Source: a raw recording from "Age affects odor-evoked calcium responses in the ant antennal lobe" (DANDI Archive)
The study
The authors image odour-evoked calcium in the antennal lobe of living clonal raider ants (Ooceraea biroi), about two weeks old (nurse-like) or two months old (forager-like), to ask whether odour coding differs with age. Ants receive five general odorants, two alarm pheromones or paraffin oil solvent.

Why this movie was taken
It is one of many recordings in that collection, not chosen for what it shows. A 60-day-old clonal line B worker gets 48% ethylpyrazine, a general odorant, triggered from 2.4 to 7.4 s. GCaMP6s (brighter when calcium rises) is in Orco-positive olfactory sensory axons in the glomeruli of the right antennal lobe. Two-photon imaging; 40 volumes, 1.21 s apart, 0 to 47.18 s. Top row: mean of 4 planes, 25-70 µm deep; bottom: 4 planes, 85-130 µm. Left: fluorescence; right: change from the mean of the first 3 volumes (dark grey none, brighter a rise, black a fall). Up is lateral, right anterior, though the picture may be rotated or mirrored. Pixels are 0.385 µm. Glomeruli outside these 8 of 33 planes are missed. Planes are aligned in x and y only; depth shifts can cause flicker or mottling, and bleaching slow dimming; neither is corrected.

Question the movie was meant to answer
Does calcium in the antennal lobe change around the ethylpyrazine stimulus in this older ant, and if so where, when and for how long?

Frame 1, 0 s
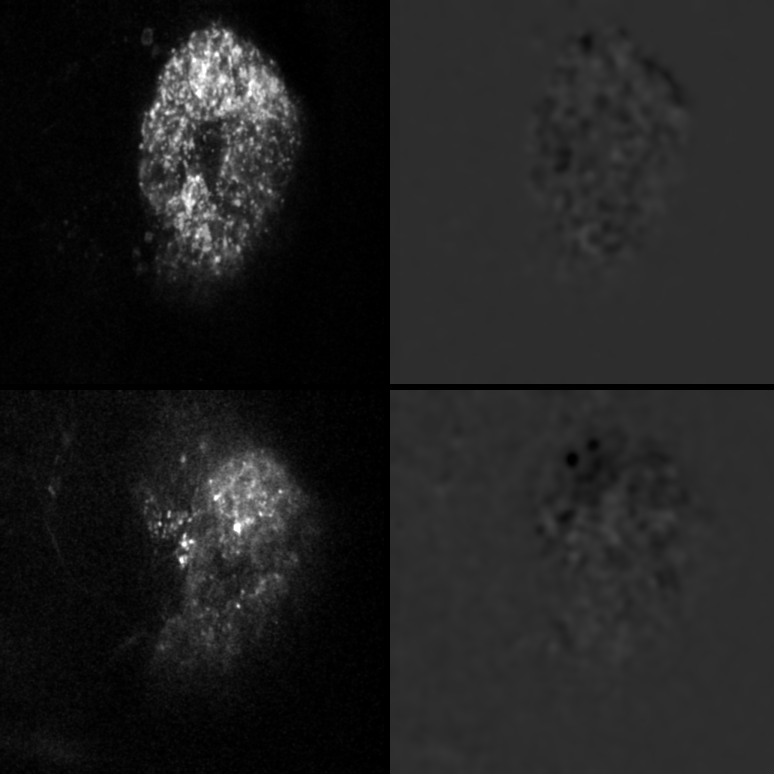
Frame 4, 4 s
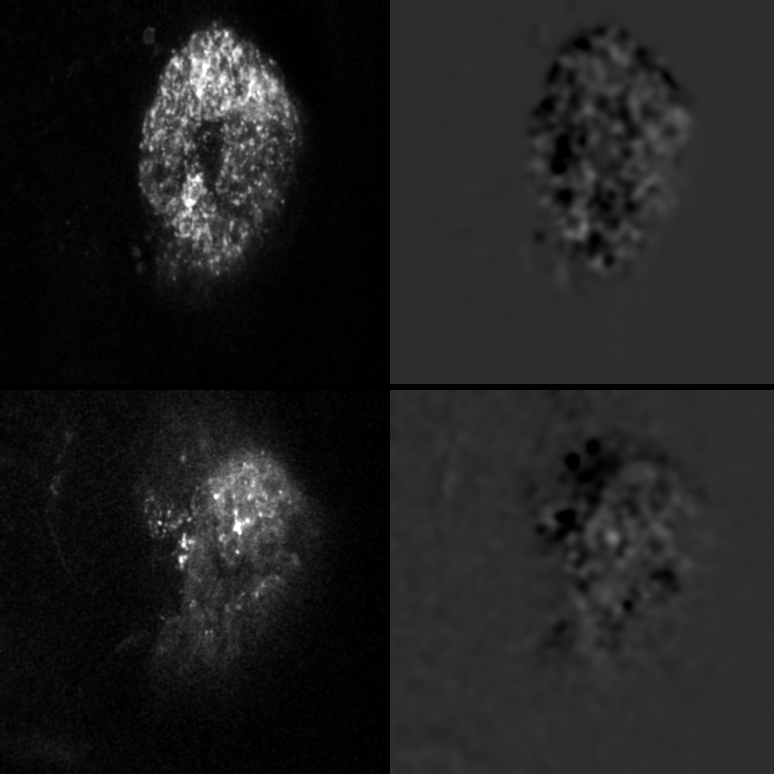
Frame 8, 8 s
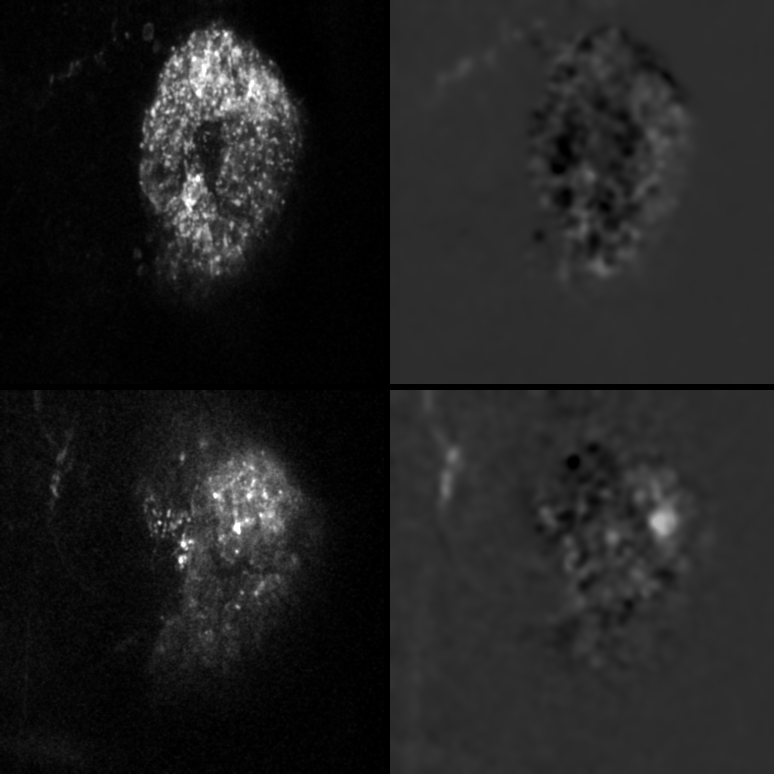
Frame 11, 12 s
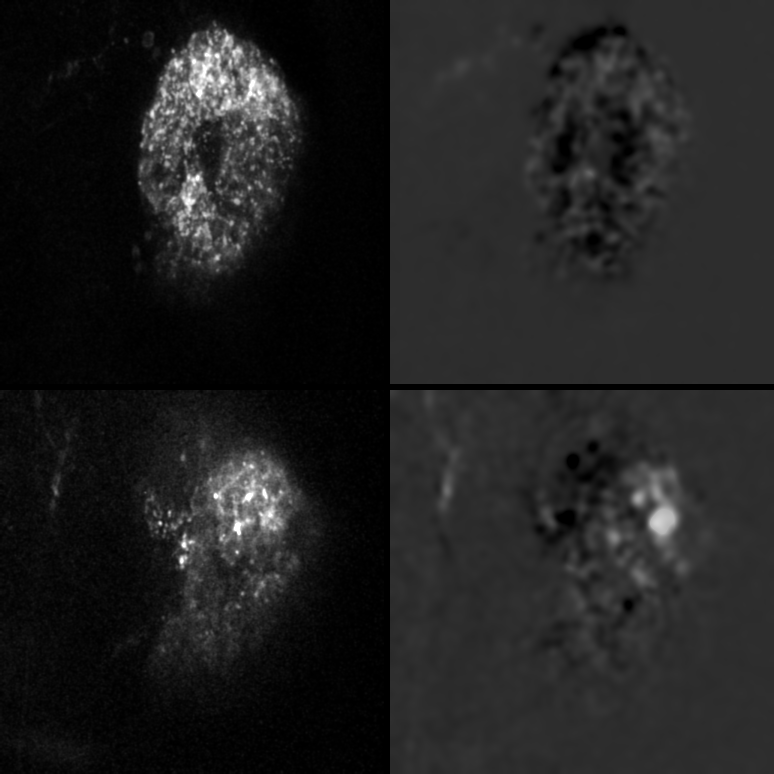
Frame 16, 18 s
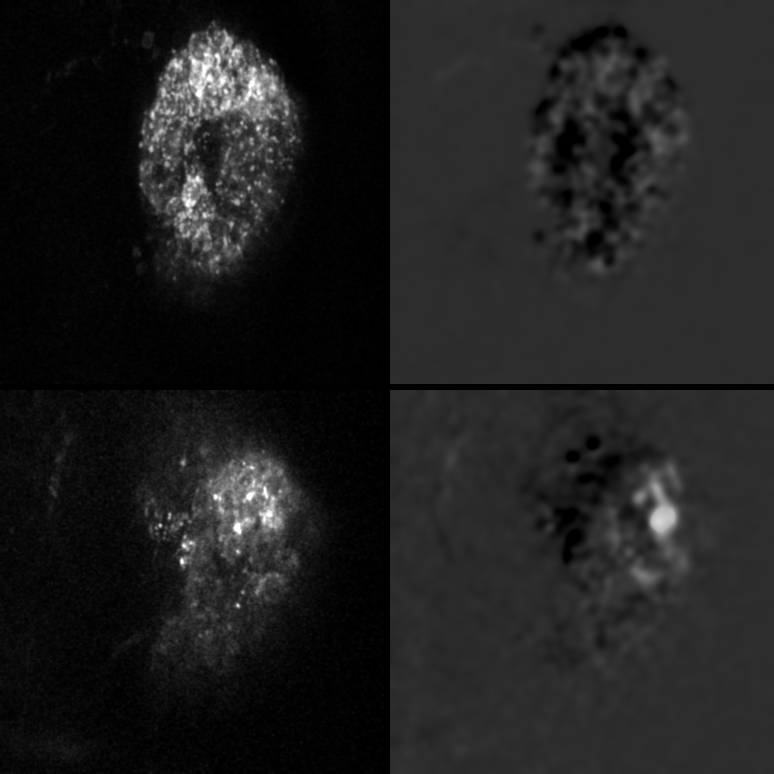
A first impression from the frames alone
Processes outside the lobe brighten before the glomerular patch and fade while the patch is still rising or at plateau. Seen: the threads are faintly visible at rest, brighten in place at 5 s, are strong at 6-8 s, weaken from 10-12 s and are nearly gone by 18-21 s. A much fainter long line medial to the deep thread also appears at about 6-8 s. The patch appears only at 7 s and peaks after 19 s. Inference: if this is calcium, a second labelled cell type responds faster and more transiently than the glomerular input, and its course resembles the trigger delayed by about two volumes. The stimulus would then have reached the ant by about 5 s, so part of the patch's delay would lie in the neurons. The threads may be ectopically labelled central neurites, efferent or mechanosensory fibres, or glia; autofluorescent tracheae moved into focus are an alternative.

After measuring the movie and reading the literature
Fibres outside ant smell centre flare at stimulus
In three of four recordings of ants smelling ethylpyrazine, a few beaded fibres outside the brain's smell centre brightened within about two to four seconds of the odour trigger and faded over roughly ten seconds, which looks like activity in unintended cells, although what drives them and what they are is untested.

The decisive tests could not be run: no full-depth stack, air-alone trial, reference dye or cell stain is available. What follows is strong on the observation, moderate on calcium, and weak on cause.

The reporter should mark olfactory sensory axons ending in glomeruli. Outside the lobe, on the side labelled posterior, beaded processes are faintly visible at rest. In this trial they brighten in place at 4.8 s, within the stimulus, reach 5.3 times (shallow) and 2.9 times (deep) baseline by 7.3 s, and decay with time constants of 8 and 10 s. A mask chosen from a different trial gives the same rise. The measured patch begins one to two volumes later and rises while they fade. The first reader's observation stands.

Main alone would not establish calcium. The lobe jolts just before onset, and nearby ring-shaped bodies are displaced at frames 6-9, though they are back in place at frame 10 with the shallow thread still fourfold up. Each row averages sparse planes, so a depth shift could mimic a rise. In the other responding subject a jolt again coincides with onset, and a resting line there rises up to 1.5-fold. The better case is the same ant's second ethylpyrazine trial. There the lobe is still at onset, the ring bodies are nearly flat, the threads rise 5.9-fold in the same pattern, and later jolts leave the shallow thread undisturbed. Calcium is the best reading, at about 80%.

Clear onsets occur in 3 of 4 ethylpyrazine trials, 3 of 6 movies, 2 of 3 subjects given that odour. The fourth has a strong late patch and at most a weak shallow rise. The one solvent trial shows a noisy rise at stimulus time and a larger one near 19 s. The one alarm-pheromone trial begins bright and fades, so it neither supports nor denies odour specificity. A general drive such as valve air, arousal or antennal movement is my preference, but it is inferred from single trials. For the same reason thread onset cannot date odour arrival, and the proposed neuronal delay of the patch does not follow.

Identity is untested. Off-target expression in central neurites is economical: leaky expression is reported in larvae of an Orco-GCaMP6s line (PMC13692247), and bee modulatory neurons have varicose protocerebral fibres (PMC5660842). Glia remain possible. The source measured lobe regions only, and its searched text does not mention the fibres. The lab's earlier paper on the line was not readable, so novelty is provisional.

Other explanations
1. Depth movement bringing static fibres or tracheae into a plane. Main and rec_16043305 alone cannot exclude it; rec_16041127 speaks strongly against it. About 20% as main cause.
2. Ethylpyrazine-specific response. All 3 strong onsets are ethylpyrazine (3 of 4 trials). Against: solvent deep beads about 2x at frames 7-8 and up to 4x near frame 17, but that baseline is noisy (0.37-1.28 in frames 1-6) and n=1; the pheromone trial was already near peak brightness, so it cannot count as a negative. About 40%.
3. Airflow-valve or mechanosensory response, arousal, or antennal movement: fits early onset; none can be separated, as no air-alone trial or behaviour record is available.
4. Glia or haemolymph-related change: not excluded, about 15%.
5. Orco-positive axons running outside the lobe: possible. Threads and the measured patch dissociate: in rec_16041127 the patch is 0.15-0.27 vs 0.95-1.1 in main while threads are equal or larger; and rec_16037431 has a strong patch and no strong thread event. Plane position differs a little between trials, and only 8 of 33 planes are seen.
6. First reader's claim that thread onset dates odour arrival so that the patch delay is neuronal: not supported; threads may follow another cue, sampling is 1.21 s, and unseen glomeruli may rise earlier.

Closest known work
Nearest opened: PMC13692247 (passages). It uses in larvae a previously generated Orco-promoter GCaMP6s line, apparently the same one; off-target or leaky expression in Orco-negative peripheral cells, and mouthpart axons through the subesophageal ganglion to the deutocerebrum. Same: the reporter is not perfectly Orco-specific. Left as new: adult brain processes outside the lobe with a calcium-like time course around stimulation.
PMC5660842 (passages): honey bee tyraminergic varicose fibres in protocerebrum. Staining only; no identity match tested here.
PMC8691435 (passages): clean air activates honey bee glomeruli. Glomeruli, not outside fibres.
PMC5030083 (passages): nearly all odours inhibit the fly's serotonergic lobe neuron. Opposite sign.
PMC13733831 (about 2,000 characters available): spontaneous calcium activity in pupal ant OSNs. Different stage and cells.
PMC9917304 (abstract only): pan-neuronal bee GCaMP6f.
PMC10334690, recalled from memory as the lab's 2023 paper on this line, is not in the open collection; it may already describe the off-target labelling.

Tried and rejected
Saturation: rejected. Selection bias: rejected by the independent mask. Global in-plane drift: lobe residual shift in main under 1.3 px, but local displacement at frames 6-9 is indicated by the ring bodies. Focus only: unlikely because of rec_16041127, not excluded. Projection: each row is the mean of 4 planes 15 um apart, so a thread moving from an unseen to a sampled plane could brighten in the mean; that could have produced the main result alone. The steep fold values depend on a small background-subtracted baseline, and bleaching makes decay tau look shorter. Thin shallow line as a static control: too noisy to use. My earlier use of the ring bodies in main as flat, and of jolts in general as harmless, was too favourable and has been narrowed. The a check other5 shallow trace was contaminated and the a check other6 patch sat at a jolting spot; both replaced in a check. Whether rec_16043305 and rec_16043536 are the same ant is unresolved (fine-pattern r 0.31; same-ant pairs 0.85-0.93; others 0.04-0.18).

